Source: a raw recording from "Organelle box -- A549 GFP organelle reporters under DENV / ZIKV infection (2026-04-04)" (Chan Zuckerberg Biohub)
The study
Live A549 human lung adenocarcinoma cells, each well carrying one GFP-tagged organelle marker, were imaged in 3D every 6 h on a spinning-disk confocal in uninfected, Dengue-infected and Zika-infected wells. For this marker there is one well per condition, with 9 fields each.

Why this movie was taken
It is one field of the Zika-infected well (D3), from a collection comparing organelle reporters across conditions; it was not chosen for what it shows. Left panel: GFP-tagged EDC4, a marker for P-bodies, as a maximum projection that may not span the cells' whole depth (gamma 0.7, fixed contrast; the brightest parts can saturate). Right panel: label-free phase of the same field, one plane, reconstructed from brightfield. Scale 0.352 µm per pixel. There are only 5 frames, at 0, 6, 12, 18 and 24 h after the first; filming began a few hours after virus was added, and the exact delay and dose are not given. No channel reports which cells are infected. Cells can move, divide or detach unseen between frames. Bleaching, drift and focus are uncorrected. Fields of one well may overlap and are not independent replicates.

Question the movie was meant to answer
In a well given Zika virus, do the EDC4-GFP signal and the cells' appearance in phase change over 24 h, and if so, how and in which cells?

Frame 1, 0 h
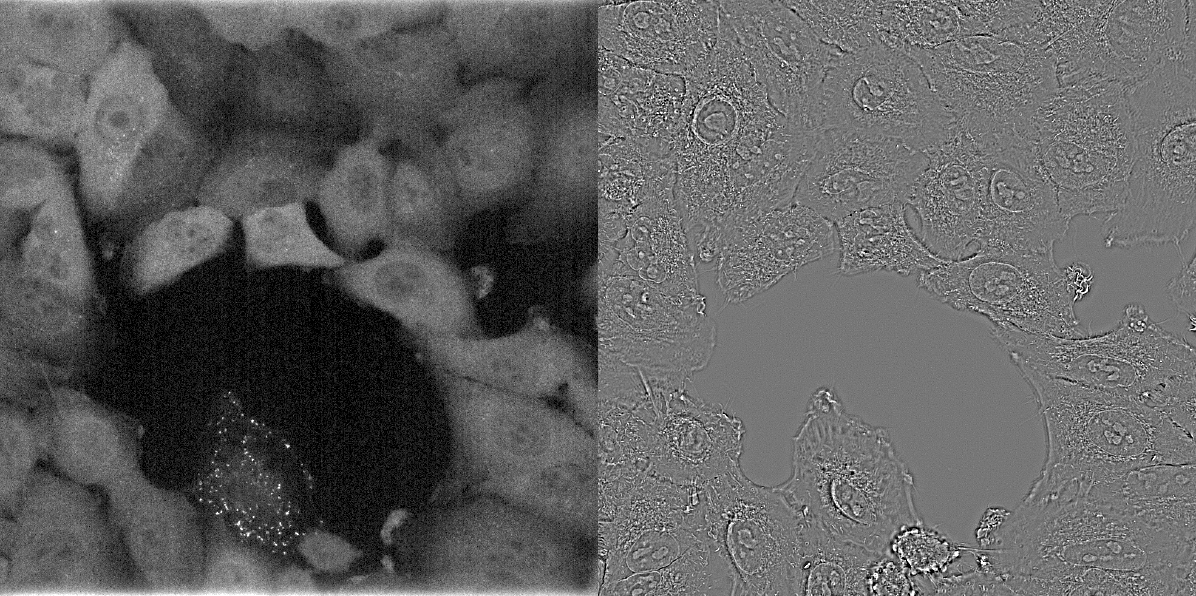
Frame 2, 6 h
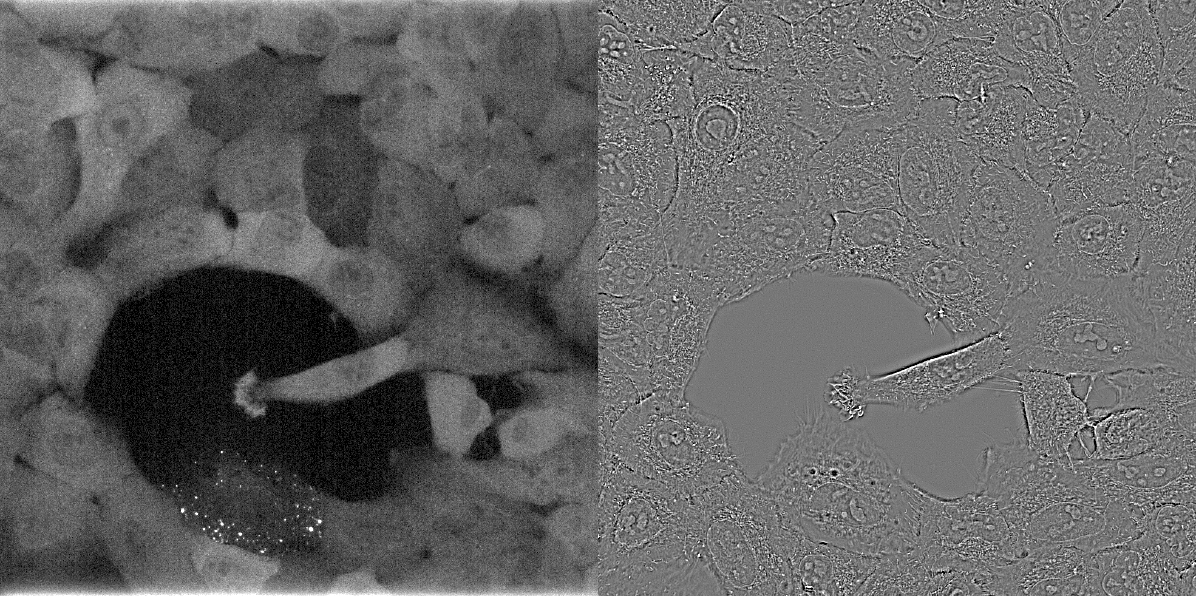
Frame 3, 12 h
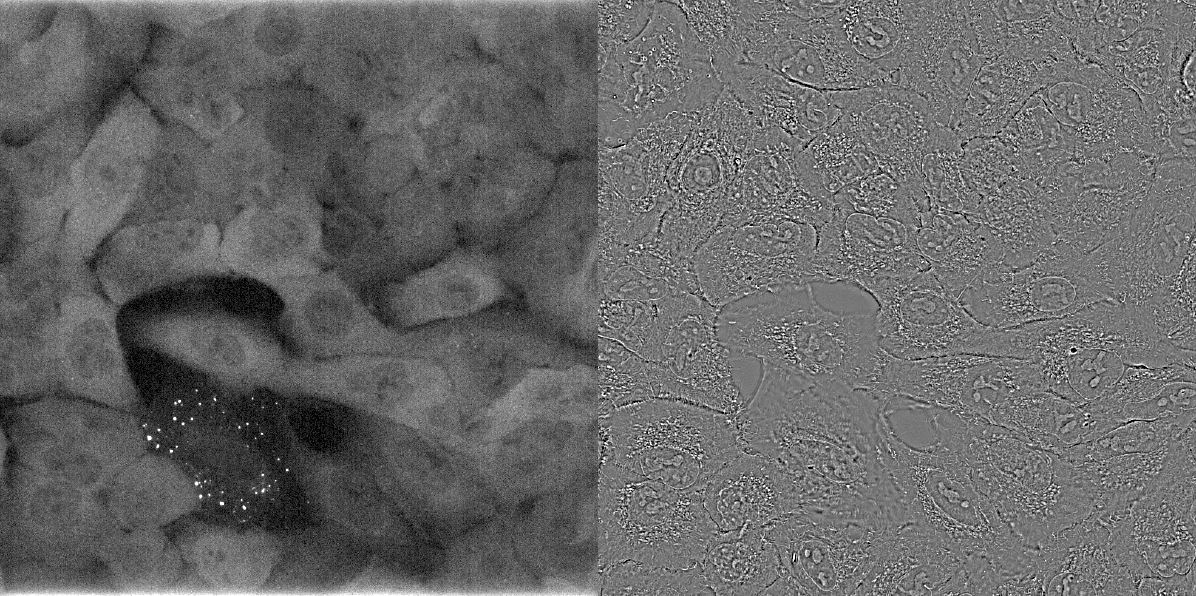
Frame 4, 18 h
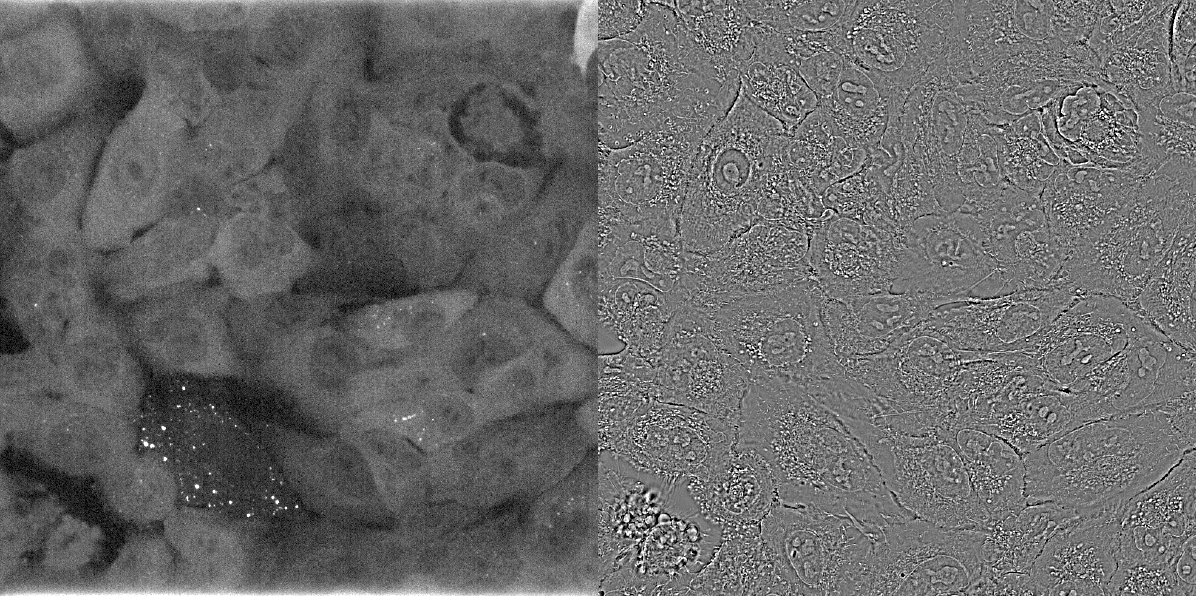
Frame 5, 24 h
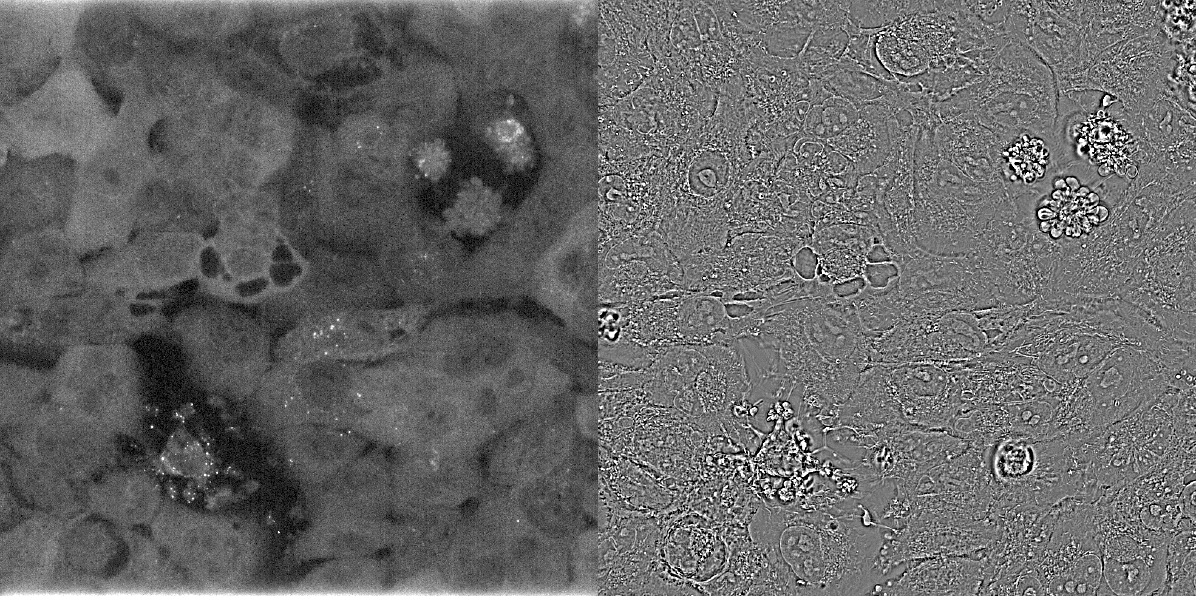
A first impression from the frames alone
Large EDC4-free compartments may mark cells that die within about 6 h. At 18 h one compact cell is surrounded by scalloped EDC4-free lobes. By 24 h the same place holds blebbed bodies. At 24 h a second cell, flat and intact at 18 h, has smooth EDC4-free compartments around its nucleus, split by thin EDC4-positive walls and closed by a thin EDC4-positive outer rim. The walls and rim fit internal vacuoles or an enclosing cell better than simple retraction. Inference: the two sites may be stages of one path (vacuoles, then compaction inside a scalloped ring, then blebbing), resembling the ER-derived vacuolar death described for Zika in other cells. Only one site was followed to death, and the second was not followed further.

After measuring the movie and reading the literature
Dark pockets around cells did not forecast death
In three Zika-well fields only 1 of 9 blebbed bodies at 24 h stood where a cell had been ringed by dark lobes 6 h earlier, so the dark pockets look more like edges peeling away than vacuoles that forecast death.

The tests that would decide this, z-stacks, extracellular dye, membrane and ER markers and faster filming, could not be run. The test that could be run came out against the claim: of 9 clearly blebbed or fragmented bodies at 24 h in three Zika fields, 1 stood where a ringed cell had been at 18 h. The other 8 places held flat or merely compact cells with no ring or pockets. The calls were made by eye, unblinded and by position, and a stage shorter than 6 h could have been missed.

The first reader did see two real things. At 18 h one compact cell is circled by a scalloped EDC4-poor zone (92-143 against 228), matched in phase. At 24 h a cell that was flat 6 h earlier has smooth EDC4-free pockets with a septum and rim. The same pixels were filled at 18 h.

At the first site the ring is crossed by strands and open on one side. The dark area and its contents grew from about 367 to 889 µm2 around three bodies. Two of these lie where flat cells were at 18 h, so probably three cells died and only one had been ringed.

At the second site the evidence is split. The right and bottom pockets lie inside the cell's 18 h area, with a rim brighter than the neighbours there, which favours vacuoles. The left pocket sits on the former border with a neighbour of similar brightness, which favours a gap. The pockets are as dark relative to their surroundings as ordinary gaps in the uninfected fields (0.27-0.32, against quartiles of 0.26-0.37), but a full-depth vacuole would look the same in a maximum projection. The cell's fate was not filmed.

The form is not specific. In the Dengue field two rounded holes with a septum were gone by 18 h with no local death, and enclosed gaps in Zika fields at 0-6 h closed.

More broadly, high-contrast phase area rises about 2.6- to 16-fold in the three Zika fields and 2.5-fold in the Dengue field. It falls in one uninfected field and rises 1.5-fold in the other. There is one well per condition, and the measure also includes living granular cells.

No paper accompanies the data. Shrinkage and blebbing of Zika-infected A549 cells are known, as are Zika vacuoles in other cell types and detachment of dying cells from neighbours.

My commitment: contraction and detachment about 65%, internal vacuoles about 25%, the single path to death about 7%. Infection of these cells and the mode of death are untested.

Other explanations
Internal vacuoles, as in Zika paraptosis-like death (about 25%). For: right and bottom pockets inside B, EDC4-positive rim and septum. Against: left pocket on a cell border; few, large, angular, peripheral pockets rather than the described ER-derived cytoplasmic vacuolization; no ER marker.
Cell-in-cell or wrapping by a neighbour (about 7%). For: ring at A; left rim at B could be the left neighbour's. Against: right and bottom rims match B, not the neighbours there.
Projection, focus or display artefact (about 3%). The maximum projection cannot have created the dark areas alone, since edges match in phase and the pixels were filled 6 h earlier, but it can hide thin cytoplasm or depth order and make gaps and vacuoles look alike.
Single path to death (vacuoles, ringed compaction, blebbing): about 7%. 0 cells seen passing from pockets to ring; 1 of 9 blebbed bodies had a ring at its place 6 h before. A stage shorter than 6 h could be missed.

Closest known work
Nearest opened: PMC7349056, same cell line: Zika-infected A549 cells show shrinkage and membrane blebbing typical of apoptosis, strongest without RIG-I; fixed day-4 images, no vacuole stage in the passages read. Left as new here: only the ring or pocket geometry in two cells, of untested cause.
PMC6971992 (opened): review of ER-derived vacuoles and paraptosis-like death in Zika-infected cells. PMC9555206 (opened): 217 of 247 infected neural progenitors vacuole-positive, by microscopy of fixed cells; cites the same in HeLa, fibroblasts and astrocytes. PMC7697661 (opened): vacuoles and apoptosis in neural progenitors, minimal death at 24 h. All differ in cell type.
PMC7810754 (opened): dying MDCK cells extruded by neighbours' lamellipodia, or detached from neighbours where sealing fails; similar geometry, no virus.
Monel et al. 2017 (PMC5470047): not in the open collection, known only through the papers above.

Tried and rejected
AGAINST MY READING: two of B's three pockets arose inside B, with B-like rims. CORRECTED: I had placed all pockets within B's outline and called the outline unchanged; the overlay shows the left one on a border, and the outline was never measured.
Dark-compartment counter, 24 h compact objects: main 16, uninfected_8 10, uninfected_3 7, ZIKV_1 7, DENV_7 6, ZIKV_5 3: the main field is highest, which goes against me, but the counter mostly finds ordinary gaps and the other ZIKV fields are not raised.
Stricter enclosed detector over all frames: 5, 4, 2, 1, 1, 2 for main, ZIKV_1, ZIKV_5, uninfected_3, uninfected_8, DENV_7. Higher in two ZIKV fields, but many hits are 0-6 h gaps, and it found only B's left pocket. Not usable as a rate.
High-contrast phase area, 0 to 24 h, px: ZIKV_8 9,818 to 100,733; ZIKV_1 6,598 to 105,601; ZIKV_5 28,158 to 72,550; DENV_7 20,448 to 50,264; uninfected_3 14,937 to 3,084; uninfected_8 10,778 to 16,427. It also picks up granular living cells, so it is not a death count.
Smooth phase texture does not separate vacuole from medium. Folders other3 and other7 were in the sandbox unopened by me and were not used.

